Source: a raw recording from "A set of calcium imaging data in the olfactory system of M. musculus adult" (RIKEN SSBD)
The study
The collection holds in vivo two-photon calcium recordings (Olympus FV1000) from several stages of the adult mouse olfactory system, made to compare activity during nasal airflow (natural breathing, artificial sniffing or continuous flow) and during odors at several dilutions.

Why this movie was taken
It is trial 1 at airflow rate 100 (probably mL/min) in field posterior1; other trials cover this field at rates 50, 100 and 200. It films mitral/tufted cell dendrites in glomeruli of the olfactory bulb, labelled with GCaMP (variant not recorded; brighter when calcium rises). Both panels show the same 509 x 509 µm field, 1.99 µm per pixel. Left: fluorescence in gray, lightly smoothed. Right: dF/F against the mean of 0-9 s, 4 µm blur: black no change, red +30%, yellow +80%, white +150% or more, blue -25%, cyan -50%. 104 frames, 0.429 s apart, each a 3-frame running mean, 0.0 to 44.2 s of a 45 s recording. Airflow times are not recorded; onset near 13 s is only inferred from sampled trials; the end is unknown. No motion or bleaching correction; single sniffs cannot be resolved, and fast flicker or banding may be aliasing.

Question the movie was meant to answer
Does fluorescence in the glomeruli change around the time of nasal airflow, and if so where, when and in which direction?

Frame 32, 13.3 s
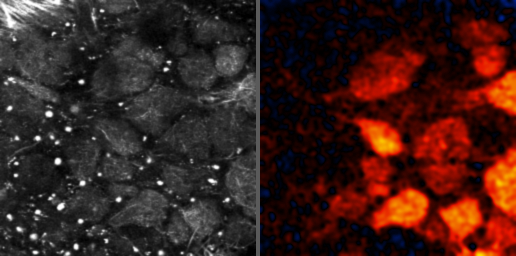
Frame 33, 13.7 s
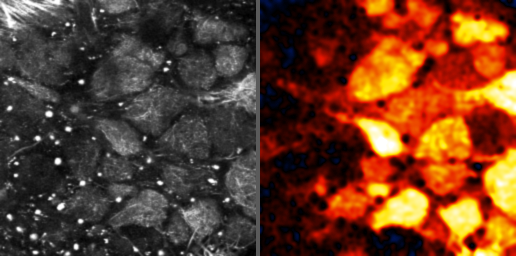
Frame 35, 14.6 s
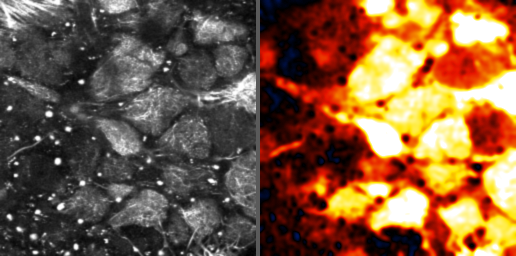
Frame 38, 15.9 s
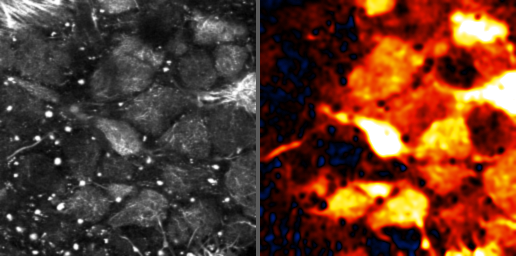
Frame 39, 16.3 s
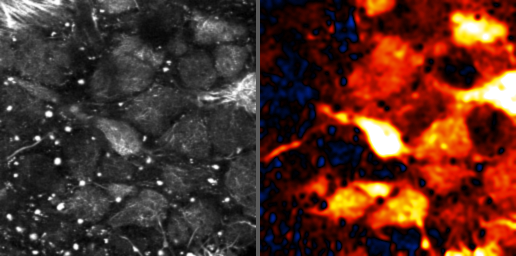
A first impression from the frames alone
Triphasic glomerulus: weak rise, suppression through the response, then a raised state lasting to the end of the trial. Frames: the tuft rises at 13.7-14.6 s, darkens from its core outward at 15.0-16.7 s, stays near -5% until about 24.5 s, crosses zero by 26.2 s and reaches about +17% near 29 s. It is still about +10% at 44.2 s. Its outline stays sharp in both signs. The notes report the same dip and later rise in six trials. A raised state for some 18 s is long for simple rebound from inhibition (inference), so a lasting change in resting drive, breathing or modulatory state deserves testing.

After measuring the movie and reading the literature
Silenced glomerulus brightens for many seconds after airflow
In six of six recordings of one field, a small unit of the mouse smell centre goes slightly quiet while most neighbours respond to air in the nose, then becomes about 20% brighter than before and fades slowly; the cause is untested.

The controls that would settle the cause are missing: no trial without flow, no change of flow duration, no breathing record and no view of the sensory axons. What follows is one tuft in one field.

When air is blown through the nose, most mitral/tufted tufts in this field brighten at about 13 s, and many fade by about 24 s. One dim round tuft at upper right differs, as the first reader said. It brightens briefly, sinks to about -6% while neighbours are still bright, crosses baseline near 26 s, reaches about +20% near 29 s and is still about +11% at the end. The sequence is present in 6 of 6 trials: three at rate 100, two at 50 and one at 200. The late rise has the shape of the tuft.

It is not lateral motion: imposing a half-pixel shift changes the tuft by under 1%, and actual drift is about half a pixel. It is not overall brightness. Averaging three frames cannot make changes that last over 10 s.

Three details need narrowing. The first brightening is probably partly light from glowing surroundings, since the dark ring gains about twice as much as the core, though their time courses match only moderately. The core-outward darkening can be rim bleed. The raised state is not a plateau: it decays, with a poorly constrained time constant of 13 to 36 s.

An off-rebound is the best account, at about 60%: a glomerulus held below rest during flow overshoots when the flow response ends. Evidence against a general rule is substantial. Of nine suppressed regions, three average above baseline late in all six trials, and only this tuft exceeds +5% in all six. The depth of the dip does not predict the rebound. The late rise is larger at lower rates, in only six trials of unknown order. Because flow timing looks constant, a delayed response to onset cannot be separated from a response to offset. Whether inhibition, loss of sensory drive or feedback is responsible is untested; in earlier work suppressed mitral/tufted calcium usually came with reduced glutamate input (PMC8059884). Breathing or arousal changes remain possible.

The precedent is close. In awake mice, glomeruli suppressed during an odor can become active after it, and the inverted pattern lasts many seconds (PMC13066794). Duration alone is therefore not strange. What is left as new is the stimulus, airflow without a stated odor, in one repeatable glomerulus. The study behind these data was not available, so it may already show this.

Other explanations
1. Sensory neurons of this type are silenced by flow and fire more afterwards (drying, cooling, ambient odor washed out). About 35%; overlaps with off-rebound, being one possible origin of it. For: PMC8059884, mitral/tufted suppression nearly always accompanied by reduced glutamate. Against: nothing direct; input not imaged.
2. Altered breathing, arousal or neuromodulation after flow. About 20%. For: offset responses follow sniff bursts in awake mice (PMC3610170); several sites rise late. Against: same time course in 6 of 6; field median flat late. Not testable here.
3. Delayed response to flow onset rather than offset. About 15%; cannot be excluded, flow duration apparently fixed.
4. Lateral or axial motion. Under 5%. Against: shift test, at most 0.84% for 0.5 px and 3.5% for 2 px; stable texture. Small axial motion has no direct measurement.
5. Bleed from neighbours. Likely contributes to phase one and the rim delay; cannot give the late rise, when the ring is +0.3 to +1.8 gray units against +4.6 to +7.1 in the core.
6. Chance wandering or a low baseline. Under 3%: same sign and timing in 6 of 6.

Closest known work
Nearest: PMC13066794 (passages and discussion opened), iScience 2026. Same: two-photon GCaMP6f in mouse mitral/tufted glomerular dendrites; ON and OFF patterns anticorrelated; rebound excitation of glomeruli after suppression; after-pattern lasting many seconds (decodable through a 50 s interval after repeated odors). Differs: awake mice, odors, population analysis. Left as new here: the stimulus is airflow without a stated odor, and one tuft is followed in single trials.
PMC8059884 (passages): mitral/tufted suppression accompanied by reduced glutamate; odors; no airflow rebound in passages read.
PMC8127944 (passages): cites rebound excitation of tufted cells after inhibition (Cavarretta 2018), allowing 1 s; much shorter than here.
PMC11908152 (passages): reproducibly suppressed glomeruli; odors; no rebound in passages read.
PMC13116878 (passages): resting glomerular activity depends on airflow and cholinergic input; no post-flow overshoot in passages read.
PMC3610170 (passages): apparent offset responses explained by sniffing in awake mice.

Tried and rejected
Rejected as the cause of the late rise: lateral motion, duplicate frames and saturation, whole-field brightness, chance fluctuation.
Rejected readings: a lasting plateau (it decays); a need for a core-to-rim wave (rim bleed suffices; not proven); a general rule that suppressed places rebound (3 of 9 regions above baseline in all trials, 1 of 9 above +5%; tile correlation only -0.25); dip depth setting rebound size (rho 0.09); my draft claim of similar size across rates (it falls with rate).
Display and averaging: a 3-frame running mean (about 1.3 s) cannot create a rise lasting over 15 s or a 10 s apart dip, but blurs onsets and may spread the first peak. The 0-9 s baseline could offset a whole trace, but the dip and rise are opposite departures from it and are measured in the left panel, not the dF/F display. The detector offset is not subtracted, so percentages are lower bounds if an offset exists. The recording ends before the tuft returns to baseline. The 0.5 ring weight is conventional, not fitted.

